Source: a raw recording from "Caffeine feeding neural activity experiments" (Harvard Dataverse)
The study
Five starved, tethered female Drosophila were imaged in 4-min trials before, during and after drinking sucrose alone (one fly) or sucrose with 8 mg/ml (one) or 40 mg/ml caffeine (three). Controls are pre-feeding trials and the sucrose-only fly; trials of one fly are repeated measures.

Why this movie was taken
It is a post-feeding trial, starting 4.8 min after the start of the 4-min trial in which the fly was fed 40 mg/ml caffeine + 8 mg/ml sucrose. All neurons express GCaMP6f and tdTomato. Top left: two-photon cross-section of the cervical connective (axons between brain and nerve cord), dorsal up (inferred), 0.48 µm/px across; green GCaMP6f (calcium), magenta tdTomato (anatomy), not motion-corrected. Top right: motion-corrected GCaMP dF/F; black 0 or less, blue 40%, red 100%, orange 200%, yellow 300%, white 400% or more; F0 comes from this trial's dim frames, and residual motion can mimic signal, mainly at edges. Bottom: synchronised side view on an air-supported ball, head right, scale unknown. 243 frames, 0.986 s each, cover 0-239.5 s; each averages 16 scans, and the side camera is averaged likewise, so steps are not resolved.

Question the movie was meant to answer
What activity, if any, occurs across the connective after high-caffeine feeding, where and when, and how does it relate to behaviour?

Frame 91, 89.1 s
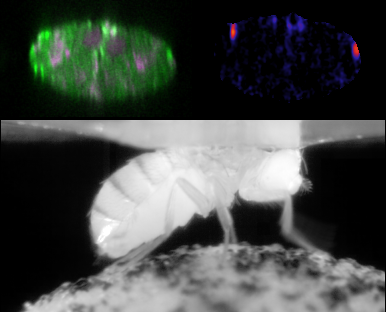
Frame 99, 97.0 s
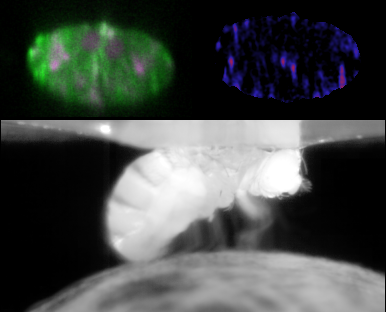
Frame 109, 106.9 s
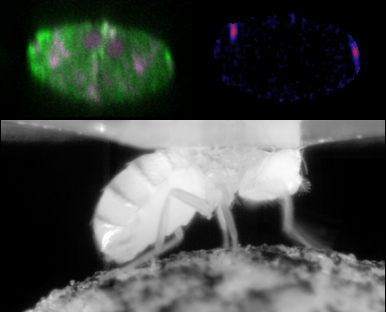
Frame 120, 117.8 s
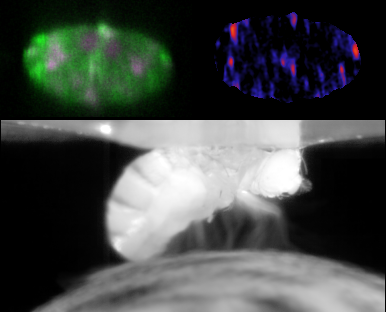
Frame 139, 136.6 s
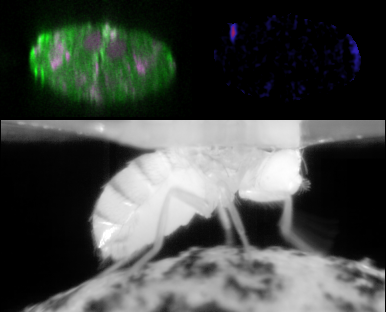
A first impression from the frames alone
The lateral pair peaks after short bursts have ended, suggesting firing that outlasts the movement. Seen: after the one-frame burst at 108.9 s the pair peaks near 140% and 120% at 109.9-110.8 s, when hind and middle legs hold the stance. After the burst at 113.8 s it reaches about 100% a second later, and at 106.9 s it is near 95% in a standing fly. Established: GCaMP6f usually decays within about a second after firing stops. Inference: passive calcium decay explains a falling tail, but not a signal that grows or holds for one to two seconds after stepping ends. The axons may keep firing as a short afterdischarge, a memory of the last bout, or a post-bout adjustment of posture. The notes call the tail mainly residual calcium; these short bursts fit that less well than the stops at 136.6, 160.3 and 221.7 s, where the signal is already falling. A foreleg often sweeps during these stops, and one-second averaging could shift the apparent peak.

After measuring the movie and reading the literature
Nerve signal lingers briefly as walking bursts end
Two groups of nerve fibres in a fly's neck stay bright for a second or two after short walking bursts, but the fly is usually still shifting the ball, replacing a leg or sweeping a foreleg, and one-second averaging plus slow dye decay can produce the delay, so firing that outlasts movement is not shown.

The claim is that two lateral axon groups keep firing after short walking bursts end. The test it needs, spike inference on the 16 Hz scans with ball speed, cannot be run here, and the tests that can be run do not favour it.

The brightness is real. After the burst at 108.9 s (frame 111) the two sites read 76/71, then 124/102, 108/104, 70/62 and 16/25 percent. Registered raw green follows (r 0.97, 0.96). Red covaries more weakly (r 0.69, 0.76), so a partial motion, focus or bleed-through contribution remains.

The behaviour is the weak link. In both burst examples the peak frame still contains movement: ball displacement and blur in 112 and 117, foreleg sweeps, and a middle leg replaced between 113 and 114. The signal is almost gone in 115, when the sweep is small. The third example, at 106.9 s, is level or falling.

Across the movie there are 12 stops with an active pair. At 6 of 12 both sites rise into the first sharp frame, which the first reader would count in favour. But 7 of 7 second still frames fall or are zero, and 0 of 22 later sharp frames with a quiet foreleg show a rise above 10 points. The least explained case is frame 65, with the ball still, no obvious foreleg sweep and a slight rise of 6 and 9 points.

One-second averaging could produce the shift. A burst ending near a bin edge makes the next bin brighter with no later firing. A purely passive tail does not fit everything: the 114/113 ratio of 0.60-0.65 exceeds the 0.41 expected for decay constants up to one second, though a slower axonal decay of about two seconds would remove most of that drive. Any remaining drive falls in frames where legs move; that movement causes it is inference.

Foreleg sweep alone fails: r is 0.62 in 15 still frames chosen after looking, but 0.09 over the movie, and 0 of 16 sweep frames between 190 and 217 carry the signal.

A lateral site lags ball motion by one frame in 4 of 4 other informative movies, including both of the sucrose fly, weakly in one. The hold at stops is less common there: 0 of 11, 0 of 10, 3 of 14 and 3 of 12. No caffeine effect can be claimed.

The passages read in the source paper treat population waves, not this. The nearest paper opened, PMC9605690, already maps walking and rest signals in this connective and warns of decay carrying over. I put unfinished movement plus decay at about 75%.

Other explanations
1) Afterdischarge, bout memory or halt signal: about 12%. For: 6 of 12 stops rise into the first sharp frame, frame 65, and 114/113 decay slower than passive for tau up to 1 s. Against: 0 of 22 later quiet sharp frames rise, 7 of 7 second still frames fall or are zero; stop at 163 falls at once (107, 57, 12).
2) Foreleg sweep as the sole driver: about 8%. For: still frames 60-160, deconvolved pair against foreleg r 0.62, 0 of 223 circular shifts as large, but n = 15 in a window chosen after looking; frames 160-243 r 0.32, p 0.04. Against: whole movie r 0.09, p 0.49; 0 of 16 sweep frames between 190 and 217 have the pair above 40%. A state-dependent link is open.
3) Motion, focus or registration artefact as main cause: about 5%. Against: green rises about 47% at L between 111-105 baseline levels and peak (0.53 in frame 115, 0.78 in 112) in raw registered data. For: red rises about 30% over the same frames (0.045 to 0.059), so part may be motion, focus or bleed-through.
4) Caffeine effect: not supported; one fly here, no pre-feeding trial, and the lag occurs in the sucrose fly.

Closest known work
Nearest: PMC9605690 (opened, passages): descending axons in the same connective; walk-encoding DNs across the dorsal connective, rest-encoding DNs near the giant fibres and at the lateral extremities; warns that slow calcium decay raises the signal in the following behaviour. Same: view, location-behaviour mapping, decay caveat. Differs: GCaMP6s, DNs only, classified behaviour, no caffeine. Left as new: only the modest one-frame lag of lateral sites against the midline, unidentified.
PMC10076225 (opened, passages): ascending neurons for walking, rest and foreleg behaviours; decay about 1 s limits matching to legs. Identified lines, not matched to these sites.
PMC9411199 (opened, passages): same kind of data, population waves only.
PMC5138832 (opened, passages): GCaMP6f kinetics outside fly axons.
PMC11446846 (not opened, abstract only): halting circuits.
A title and abstract search for activity outlasting walking gave no direct match.

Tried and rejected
Missing decisive test: 16 Hz deconvolution with ball speed; not possible here. My first draft said that no still frame shows a rise; the stop list contradicts that for first sharp frames (6 of 12, frame 65 the cleanest), and it is corrected. Ball-motion regression with exponential kernels explains at most 0.11 of variance in frames 60-130; adding foreleg gives 0.16-0.49, but long kernels absorb slow trends, so not relied on. That low value also means my motion index is a poor predictor in this window, which counts against the movement account. Ball sharpness depends on ball texture and ignores legs, so still frames are approximate; counts differ by threshold (9 or 7 stops in a check). Artefact test with red was not clean. High-caffeine fly 2 uninformative.

